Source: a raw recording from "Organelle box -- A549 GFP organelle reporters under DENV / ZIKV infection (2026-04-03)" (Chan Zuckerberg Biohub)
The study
Live A549 human lung adenocarcinoma cells, each well carrying one GFP-tagged organelle marker, were imaged in 3D every 6 h on a spinning-disk confocal, either uninfected (two wells) or infected with dengue or Zika virus. The collection allows organelles and cell shape to be compared across these conditions.

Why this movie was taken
It is one field of uninfected control well B3, one of 17 control fields with this marker (wells A3 and B3); 9 dengue and 9 Zika fields share its layout and fixed contrast. It was not chosen for what it shows. Left: GFP-tagged PNPLA2, a lipid-droplet marker, as a maximum projection that may not span the cells' whole depth (gamma 0.7; the brightest parts can saturate). Right: label-free phase, one plane, same field. Four frames, at 0, 6, 12 and 18 h after the first; 0.352 µm per pixel, each panel about 210 µm wide. No virus was added to this well. Cells can move, divide or detach unseen between frames. Bleaching, drift and focus are not corrected. Fields of one well may overlap and are not independent replicates.

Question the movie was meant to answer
In uninfected cells, do the PNPLA2 signal and the number, shape and arrangement of the cells change over 18 h, and if so how, as a baseline for the infected wells?

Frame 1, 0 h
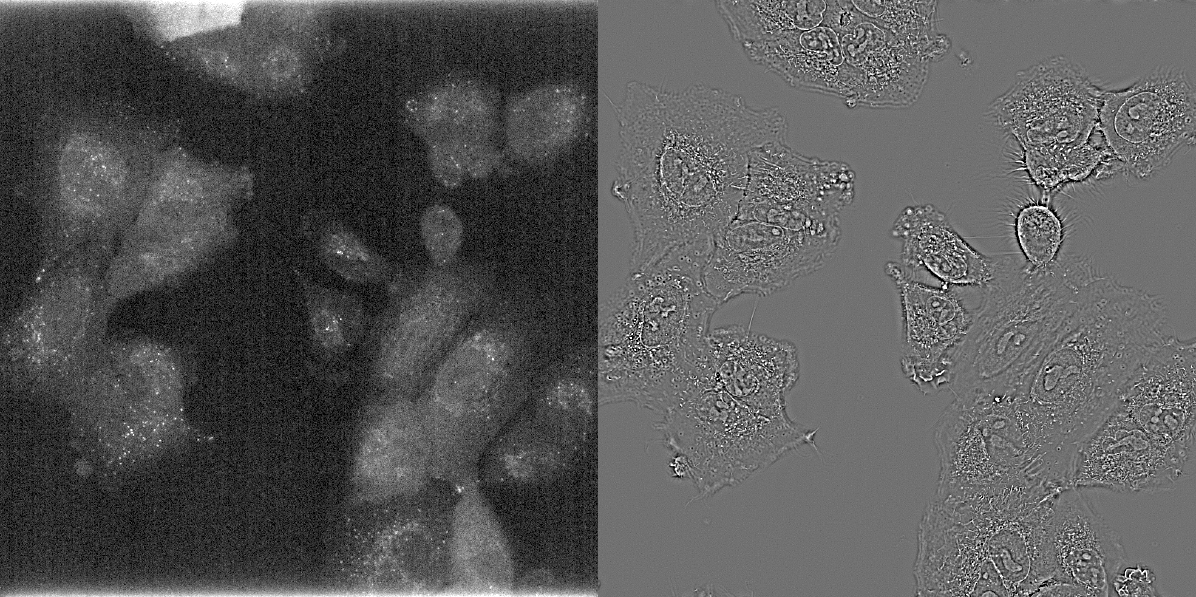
These A549 cells carry GFP-tagged PNPLA2 (ATGL), the lipase that removes the first fatty acid from stored triglyceride. In other work, PNPLA2 moves between the cytoplasm or ER and the lipid-droplet surface, where its activator CGI-58 and inhibitors such as G0S2 set how fast fatty acids are released, largely to mitochondria. Dengue and Zika are known to alter droplet metabolism (PMC7662613), so these uninfected cells show how much the marker and the cells change without virus.

At the start, about two dozen cells, some cut by the field's edge, form spread, subconfluent islands with open substrate between them. Most PNPLA2 appears as a diffuse haze, with small puncta in many cells that are probably enzyme on droplets, although GFP alone cannot prove it. Puncta are scattered through one lower-left cell, or closely joined pair, extending into its pointed corner, but clustered beside the nucleus in two small neighbouring cells in the gap. Phase granules outnumber the GFP puncta, so many are probably other organelles. One cell at the upper edge is far brighter, probably a high expresser; little of it is saturated, yet it is smooth, with few if any puncta.

Most cells are flat with thin margins. One small, compact cell bristles with fine retraction fibres, and a short, thin bridge joins it to the equally fringed lower end of the upper-right group. The two are probably sisters respreading after a division just before filming, although that division was not seen.

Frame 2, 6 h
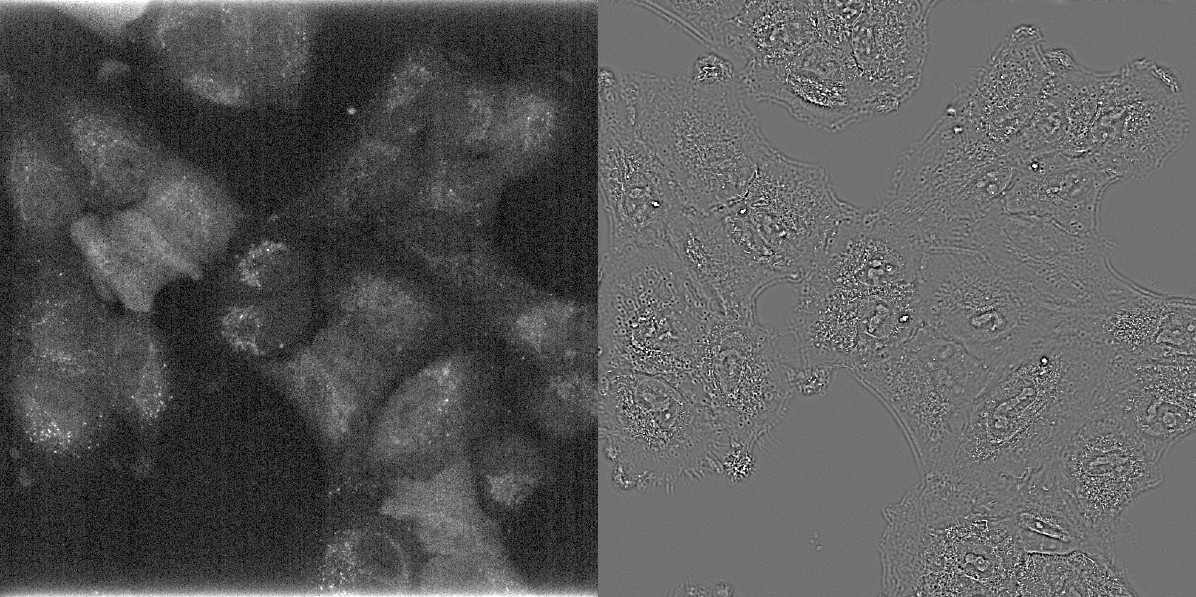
The cells have spread and migrated until their separate islands nearly form one sheet; they covered about 57% of the field and now cover 72%. Their thin margins now meet across the former central gap, leaving rounded openings, consistent with actin-driven lamellipodia and new cell-cell contacts. The upper-right group has flattened toward the centre. The compact, bristly cell and its fringed partner are no longer recognisable; two flat neighbouring cells below that group are probably the pair, now respread. I count a few more nuclei, which could reflect division or cells entering the field.

Diffuse PNPLA2 holds about the same level, but bright puncta are roughly a fifth fewer although cells cover more area, so they have thinned out across the sheet. The enzyme may have left droplets, droplets may have been consumed or, less likely, slight blur may hide some. Cells differ: two adjoining central cells, probably the former small pair now spread and moved left, carry denser puncta curved around one side of each nucleus. Droplets may have gathered there or more enzyme may have bound them; flattening could also make them clearer. The very bright upper cell has largely left the field, probably by migration, so its loss from view does not show falling expression.

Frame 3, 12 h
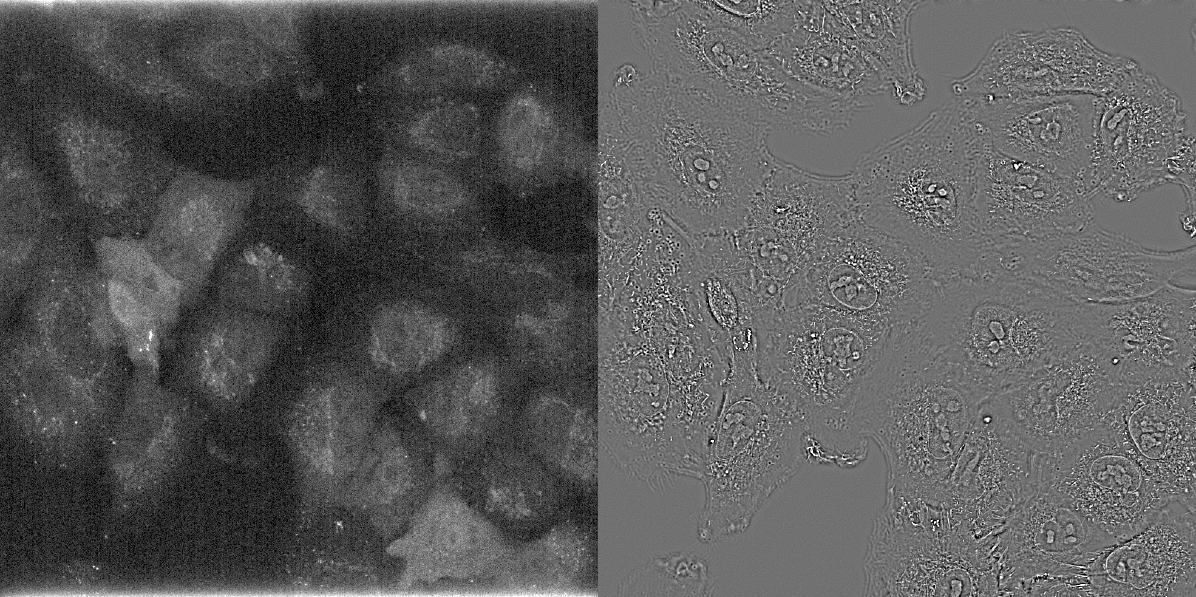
The sheet is closing and becoming more crowded, with cells over about four fifths of the field. Neighbouring cells have sealed the small opening beside the central pair, and a left-hand cell pushes a tapered protrusion into the lower gap, although open substrate remains there and near the upper and right edges. Nuclei are packed more closely, especially at lower right, and I count a few more. Proliferation probably contributes, but no mitotic figure is visible and cells may have migrated in.

Bright PNPLA2 puncta become fewer again across the field, while the diffuse pool holds steady. The lower-left cells show this most clearly: they have lost about a third of their bright puncta, but those that remain are as bright as before. Enzyme release or droplet loss fits this better than bleaching. The central pair keeps its juxtanuclear signal: it is now coarser patches at the upper end of one cell and looser puncta around the nucleus of the other, so the droplet-like pool probably rearranged as the cells turned and moved. A strongly expressing cell, narrowed between neighbours, has gained a few intense spots in its tail. They coincide with a small cluster of refractile granules, so they could be enzyme on droplets, lysosomal GFP or a cell fragment.

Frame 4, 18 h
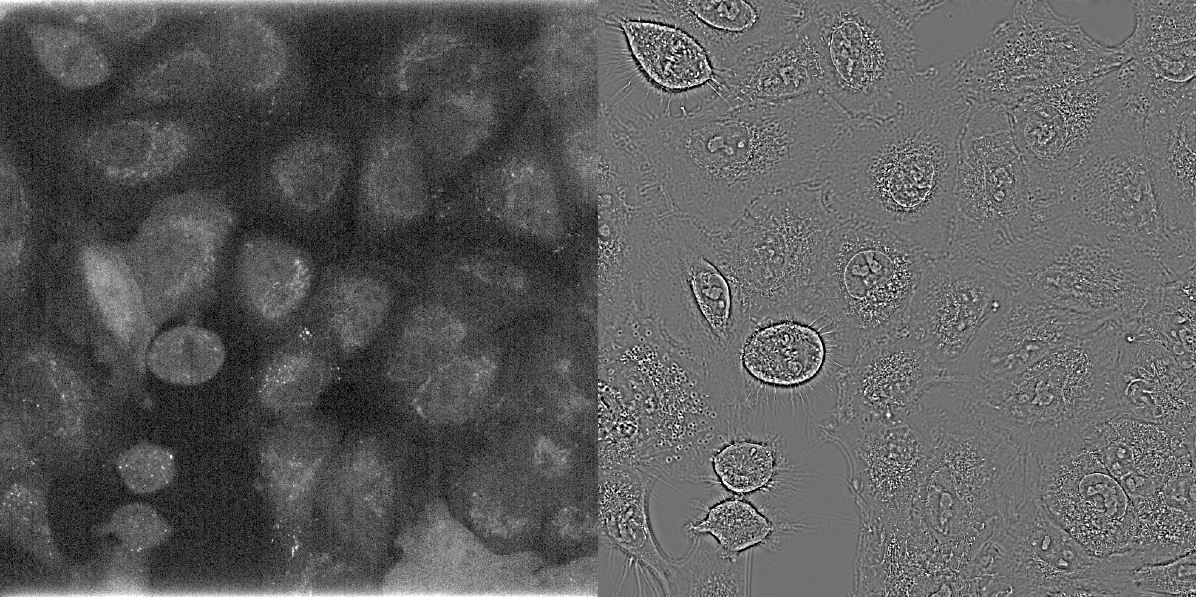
Uninfected cells are dividing within the growing sheet, which now covers about nine tenths of the field. Beside the narrow, strongly expressing cell, one cell has rounded into a smooth oval about 28 µm long, held by fine retraction fibres. Rod-like chromosomes line up across its middle in phase, exactly where a dark band crosses its diffuse PNPLA2 signal, so this is very probably a metaphase plate excluding the GFP. The retracted, spindle-shaped cell at upper left shows the same aligned rods, dark band and missing nuclear outline, so it is very probably a second mitotic cell that has not fully rounded. In the lower gap, two small, fibre-fringed cells, still touching, replace the cell with the tapered protrusion and are probably its daughters, the angular one beginning to respread. Division is thus a source of the rising cell number, alongside any migration.

Elsewhere, spreading cells have closed the upper-central and right-hand openings. The upper partner of the central pair keeps its PNPLA2 crescent, now on the nucleus's right. The lower partner could be the mitotic oval, its puncta dispersed, or the neighbour below the crescent cell with discrete puncta; both lie equally close. The narrow cell's intense spots are gone. Bright puncta across the field stay near the 12 h number, though the lower-left cells lose more. A left-hand cell is crowded with phase-dark vesicles that carry few puncta, so these are other organelles or droplets with little lipase.

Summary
These A549 cells build a sheet by spreading, migrating and dividing, while each cell keeps its own balance between diffuse and punctate PNPLA2, and bright puncta thin out overall. In other work, PNPLA2 on droplets releases fatty acids from stored triglyceride, so the puncta are probably droplet-bound lipase, though nothing here measures lipolysis.

At 0 h about two dozen cells formed separate islands, among them a fringed, bridged pair that had probably just divided. By 6 h their thin margins had met across the central gap, and by 12 h neighbours had sealed a small opening and nuclei were packed more closely. By 18 h most gaps had closed. Two very probable metaphase cells and two small, probable daughter cells then showed that division contributes to the increase, although cells also crossed the field's edges.

PNPLA2 stayed mostly diffuse, at a steady level. Bright puncta fell by about a third, mainly by 12 h, while the area covered by cells grew. A central pair carried dense juxtanuclear puncta at 6 h and kept them, rearranged, at 12 h. One partner still had a crescent at 18 h. Intense spots in a narrow, strongly expressing cell appeared at 12 h and were gone at 18 h.

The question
The movie answers it partly. Cell number and arrangement clearly change: about two dozen cells become nearly forty, and cover rises from about 57% to 91% of the field (0 versus 18 h). Most cells remain flat, but some are compact or rounded without virus (0 and 18 h), mostly in or just after probable division, so rounding alone should not be read as infection damage.

The diffuse signal does not clearly change. Bright puncta per area of cells fall by more than half (about 12 to 5 per 1,000 µm²), with little further change after 12 h. Three other control fields, from both wells, also fall, by about 30 to 45%; in one, the total number does not. A lower puncta density in infected cells therefore cannot be blamed on virus without time-matched controls. Bleaching alone is unlikely, since the diffuse pool holds, but slight blur, spreading and cells entering or leaving may contribute. Six-hour steps prevent secure tracking, and all 17 control fields are needed for a firm baseline.

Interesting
1. Bright puncta thin out while diffuse PNPLA2 holds (0 to 12 h). Growing cells may be using up stored lipid, or enzyme may leave droplets. I am fairly sure of the decline, not of its cause. A neutral-lipid dye, with and without fresh medium or the PNPLA2 inhibitor NG-497 (PMC9011347), would separate these.

2. The strongest expressers look smooth, with few puncta (upper cell at 0 h; left-hand and lower-right cells, 6 to 18 h). Excess lipase could be depleting their droplets, as ATGL overexpression does in fly border cells (PMC13539429), or diffuse GFP could be hiding them. Confidence is low. The same dye and inhibitor would test it.

3. The central pair's puncta stay beside the nucleus for at least 6 h, and for 12 h in one partner. Microtubules may hold droplets near the centrosome. I am fairly sure of the clustering, but not of its cause. Labelling lipid and centrosomes, then applying nocodazole, would test this.

4. Of the two probable daughters at 18 h, the rounder shows clear puncta and the angular one fewer. Droplets may be shared unequally, or respreading may change PNPLA2 binding. Confidence is low: one pair, whose division was not seen. Imaging every few minutes with lipid and DNA dyes, in many divisions, would test it.

